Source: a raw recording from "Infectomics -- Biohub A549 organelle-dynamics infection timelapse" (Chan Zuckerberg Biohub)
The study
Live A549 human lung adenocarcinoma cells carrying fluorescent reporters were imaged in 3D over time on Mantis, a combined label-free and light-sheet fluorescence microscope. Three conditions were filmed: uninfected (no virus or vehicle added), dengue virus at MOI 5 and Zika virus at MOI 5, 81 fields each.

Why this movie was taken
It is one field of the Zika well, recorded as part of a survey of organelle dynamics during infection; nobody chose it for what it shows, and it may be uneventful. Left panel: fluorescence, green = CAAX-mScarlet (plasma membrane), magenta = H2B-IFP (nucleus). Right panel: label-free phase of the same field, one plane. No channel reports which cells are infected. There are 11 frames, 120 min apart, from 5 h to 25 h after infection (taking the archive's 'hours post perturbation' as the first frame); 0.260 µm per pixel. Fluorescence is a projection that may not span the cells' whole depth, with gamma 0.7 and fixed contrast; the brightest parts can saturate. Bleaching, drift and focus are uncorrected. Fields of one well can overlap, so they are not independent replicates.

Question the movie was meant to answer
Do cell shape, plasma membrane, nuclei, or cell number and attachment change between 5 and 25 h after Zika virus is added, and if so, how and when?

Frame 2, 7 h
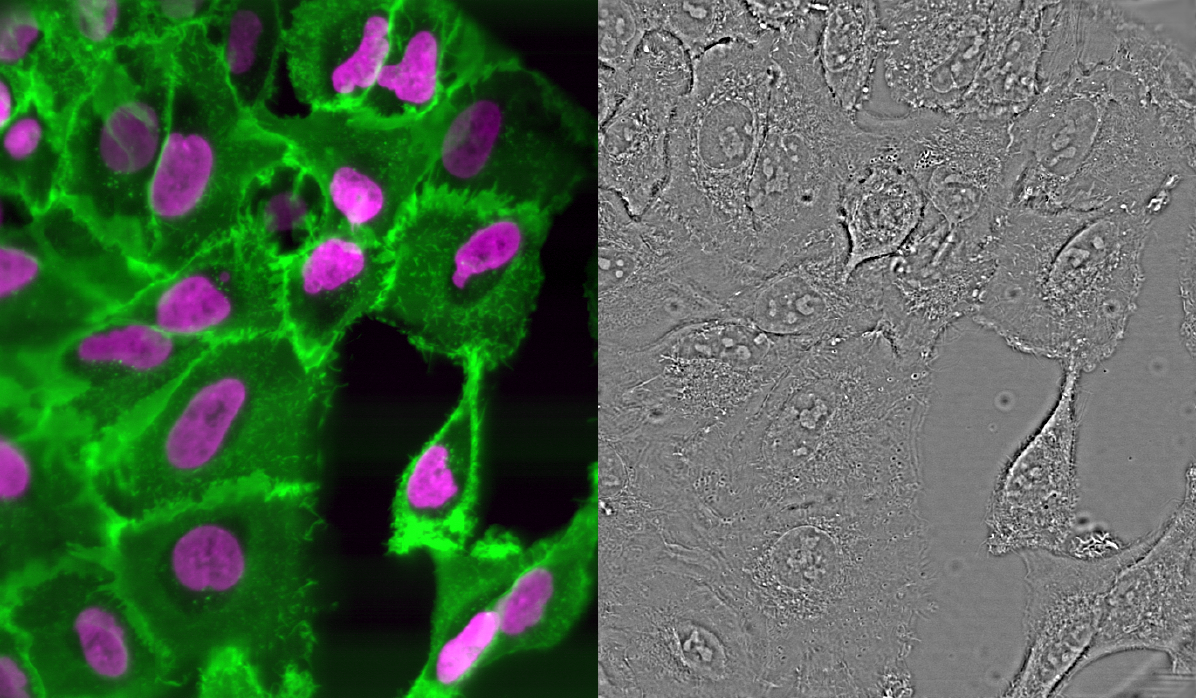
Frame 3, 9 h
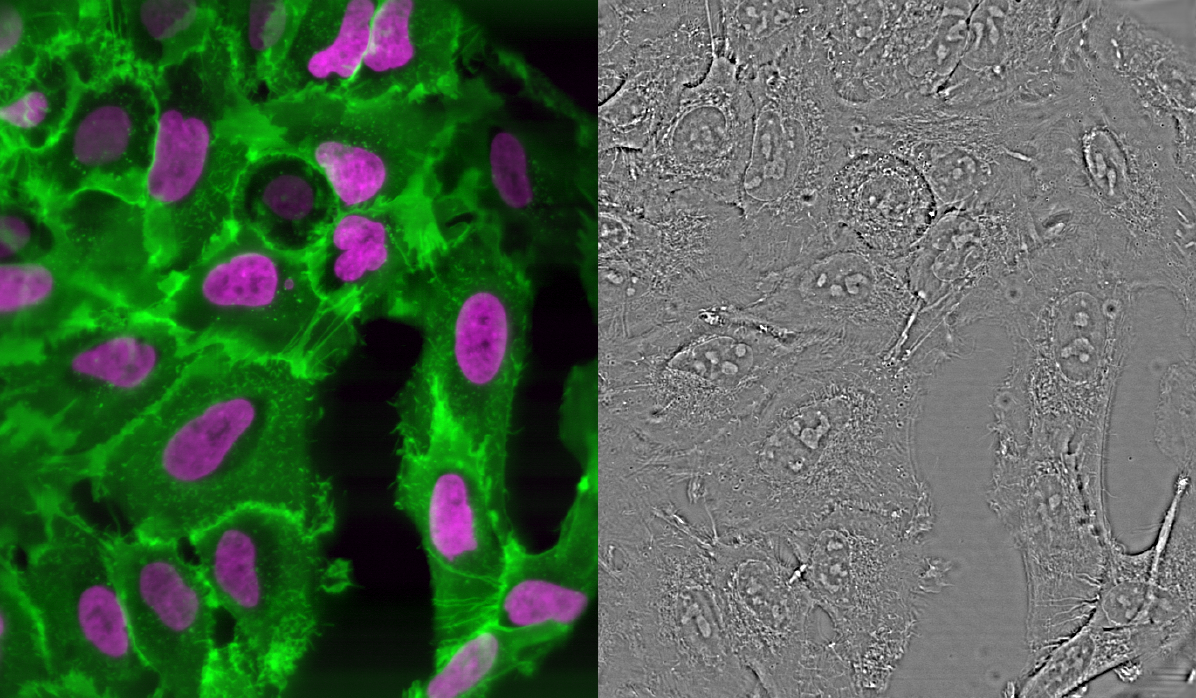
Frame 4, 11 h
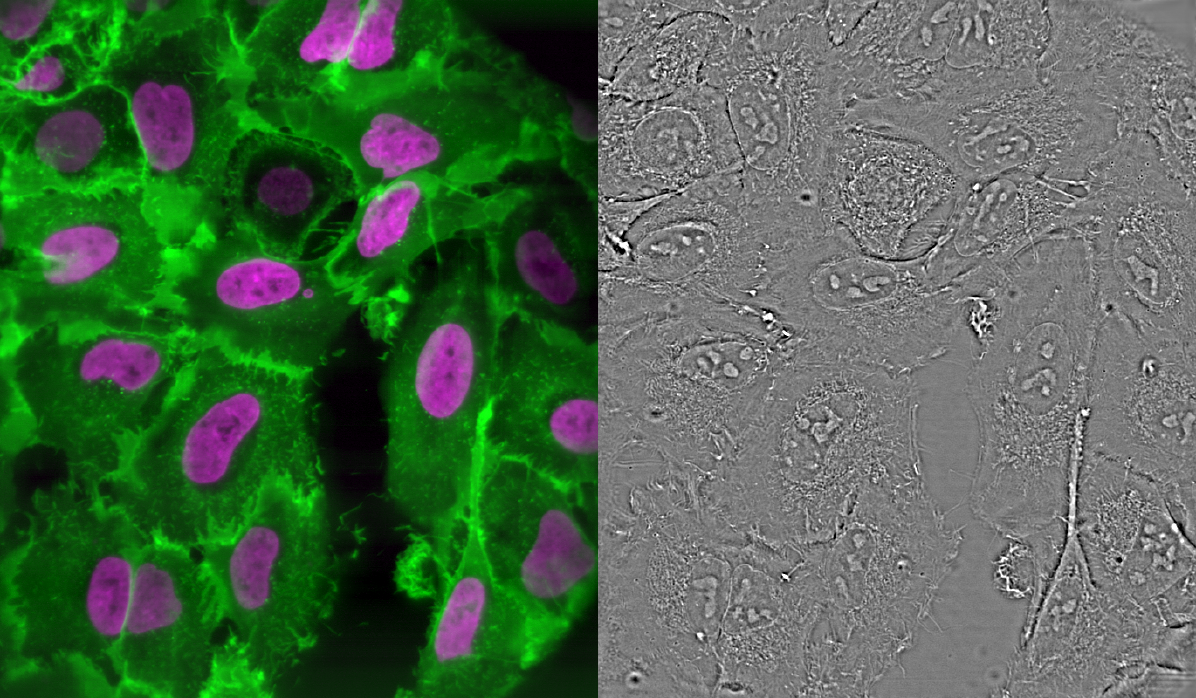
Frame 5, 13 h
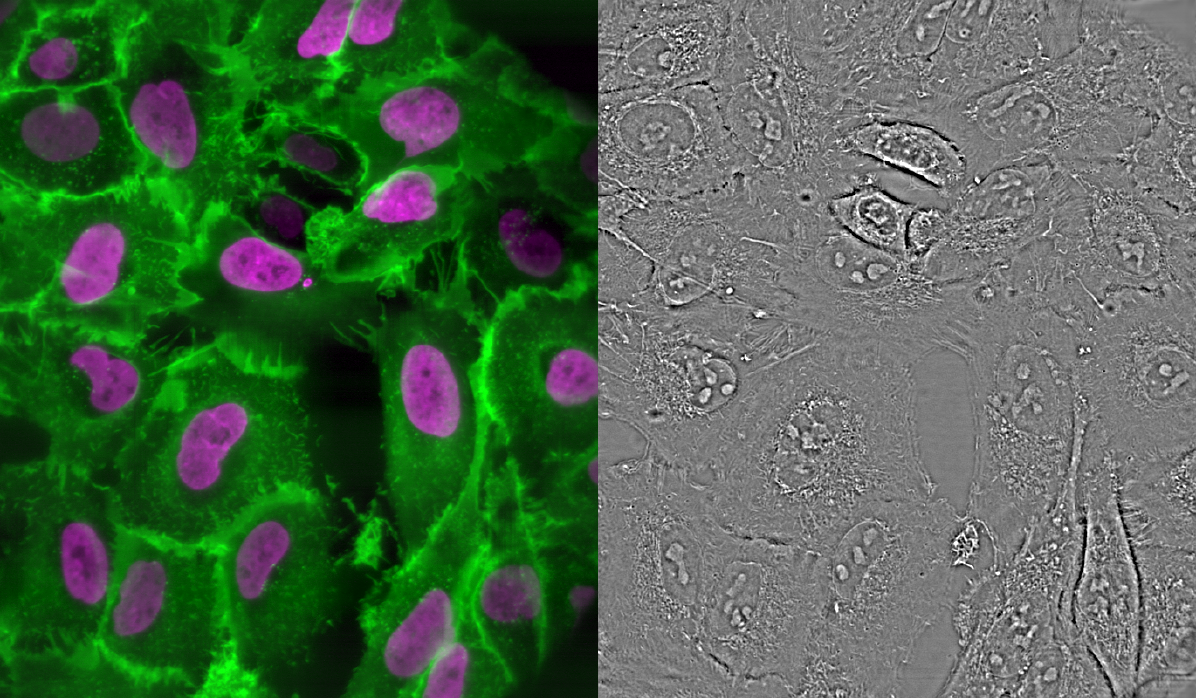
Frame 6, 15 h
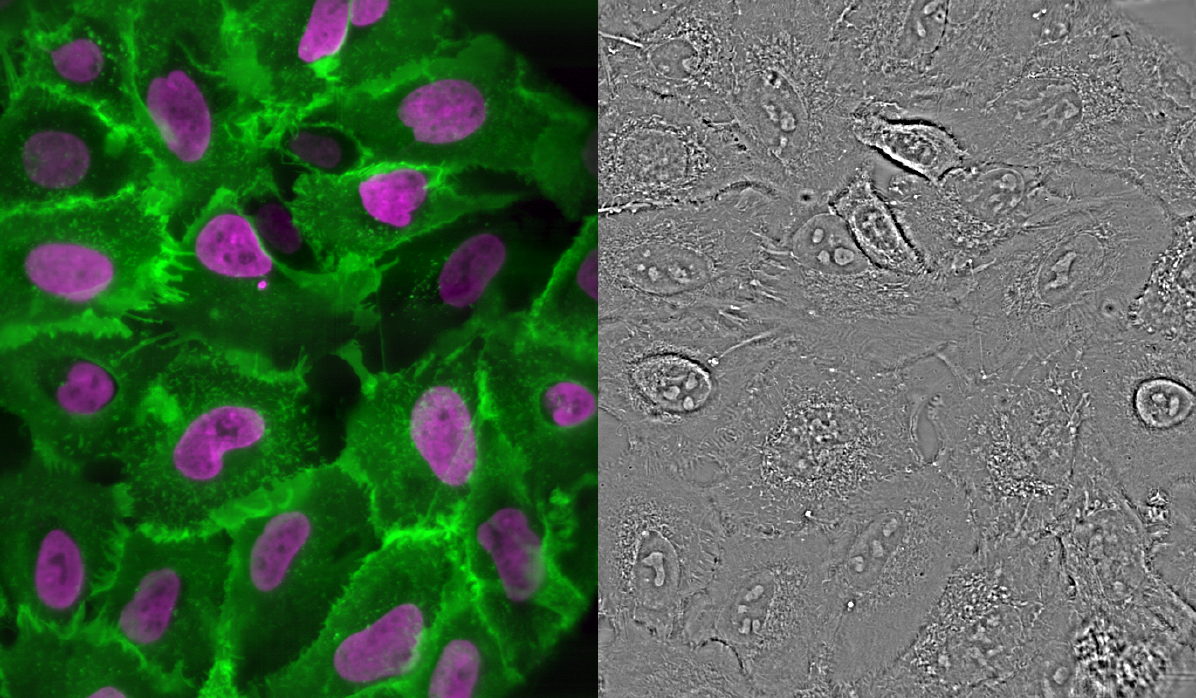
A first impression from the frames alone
Probable sisters joined by a chromatin bridge stay neighbours for about 18 h and break up in the same 2 h interval. Seen: two compact nuclei replace one at 7 h, an H2B thread joins them until at least 15 h, both look largely intact at 23 h, and at 25 h condensed H2B specks in a granular mass replace both. Known: bridges can break and damage DNA, and sisters often share death timing through inherited protein levels. Inference: shared infection before division, shared bridge damage, a death signal passed between them or chance could all explain it. The pairing is notable because the other losses are scattered through the field.

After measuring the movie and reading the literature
Bridged sister cells apparently merge, then die
In one case, two daughter cells joined by a DNA thread seem to lose the membrane between them at 19–21 h, so their joint death at 23–25 h may be the death of a single two-nucleus cell; no test of cytoplasm mixing was possible.

This is one pair in one of six movies, and the deciding test, cytoplasmic mixing, cannot be run here. The nuclear sequence the first reader described holds up. That two separate cells died together is doubtful.

One nucleus at 5 h is replaced at 7 h by two sharing its H2B signal almost equally: 3422 units become 1698 and 1769. An H2B thread runs from the upper nucleus towards the lower one. It exceeds background at 13, 15 and 19 h but not 17 h, and by 17–19 h it no longer clearly reaches the other nucleus. Both nuclei are smooth at 23 h and gone at 25 h, replaced by H2B specks in one granular mass.

The membrane channel changes the reading. A CAAX seam separates the nuclei in seven of seven frames from 7 to 19 h, with a barrier 2.5 to 4.3 times the level over the nuclei. It falls to 1.24 and 1.17 at 21 and 23 h. Among 117 other tracked transitions starting at 2 or more, one fell below 1.5 and none below 1.3. No border is seen through the shared-looking cytoplasm in phase or contrast-equalised CAAX, while another pair in the field keeps its seam to 25 h. I put one binucleate cell at death at about 70%, and regression along the bridge at about 55%.

Some measurements count against this. Separate, overlapping cells in the uninfected field scored 1.16–1.49, so the projection, sampled every two hours, could hide a border. A simpler peak-over-median profile agrees from 9 h on but misses a visible seam at 7 h and in a control pair at 21 h. Neither of two other bridged pairs merged or died, although one shows a falling ratio, 1.5 at 25 h. Only about a fifth of the H2B signal was recovered in the remains.

Joint death therefore needs no signal through the bridge. Chance is also possible: two separate cells elsewhere broke up in one interval.

The nearest paper I opened is PMC8699595: bridges delay abscission and may end in furrow regression and tetraploid cells, which are often eliminated. PMC12217976 and PMC5192180 agree. Sister death times can correlate without merging (PMC6303304), and Zika causes missegregation and progeny death in neural progenitors (PMC5180086). What is left is a possible instance with an unusually long delay, at least 12 h. Infection, mechanism and cause of death are untested. Ten-minute 3D imaging with a dye-transfer marker and infection reporter would decide.

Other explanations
1. Two separate sisters dying together (shared infection or inherited state), with a slanting or overlapped border hidden by the projection at 21–23 h: about 23%. For: overlapping control cells scored as low as 1.16; sister death times correlate in vincristine-treated leukaemia cells (PMC6303304). Against: 0 of 117 transitions; seam absent in both last live frames.
2. Bridge damage or a signal through the bridge kills both separate cells: under 5% as sole cause. Against: 0 of 2 other bridged pairs died.
3. Two independent deaths by chance: about 4%, given that in field_B_4_007003 two separate cells ~60 µm apart broke up in the same interval. 
4. Virus-driven fusion (a way to get one shared cell): about 5%. ZIKV E/prME fuses insect cells in an expression assay (PMC6071280, abstract only). No larger syncytium was noticed.
5. Tracking or display artefact: about 3%. The pair is bright, followed in every frame, and the change is local.

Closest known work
Nearest: PMC8699595 (opened), review of the abscission checkpoint. Same: chromatin bridges delay abscission for hours and can end in furrow regression and tetraploid cells, which it says are normally eliminated by p53-dependent apoptosis or senescence. Left as new: only a possible instance of merging 12 h or more after division in a Zika-exposed culture, with death of both nuclei 2–6 h later.
PMC12217976 (opened): persistent bridges lead to regression with binucleate progeny or bridge rupture. Differs: BLM and replication stress.
PMC5192180 (opened): bridged DLD1 divisions end binucleate when Aurora B S227 cannot be phosphorylated. Differs: perturbed checkpoint, no virus.
PMC11090133 (opened): late furrow regression in human hepatocyte organoids. Differs: no bridges, still in late M phase.
PMC6303304 (opened): sister times to death correlated, r=0.54. Differs: drug, leukaemia cells, separate cells.
PMC5180086 (opened): Zika in neural progenitors gives chromosome lagging, micronuclei and progeny death in H2B live imaging. Differs: cell type, 24–72 h; no re-merging in passages read.
PMC6071280 (abstract only): Zika E/prME induces fusion between insect cells.

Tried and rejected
Plain H2B line profiles across the thread: swamped by nuclear glow, replaced by a ridge measure. Integrated H2B in the remains, to see whether both nuclei are represented: about a fifth recovered, inconclusive. Raw low barrier scores as a false-positive rate: 30 of 302 measurements excluding none but the target were low, mostly lobed or binucleate cells but some separate overlapping cells, so I used tracked transitions instead. The one other drop below 1.5 (to 1.42) pairs this same lower nucleus with a dim neighbour whose border is still visible. Per-line peak/median: fails to flag two visible seams. Automatic barrier tracking of the bright control pair failed at the image edge. No formal sister versus neighbour death-time test: too few deaths in the opened fields.

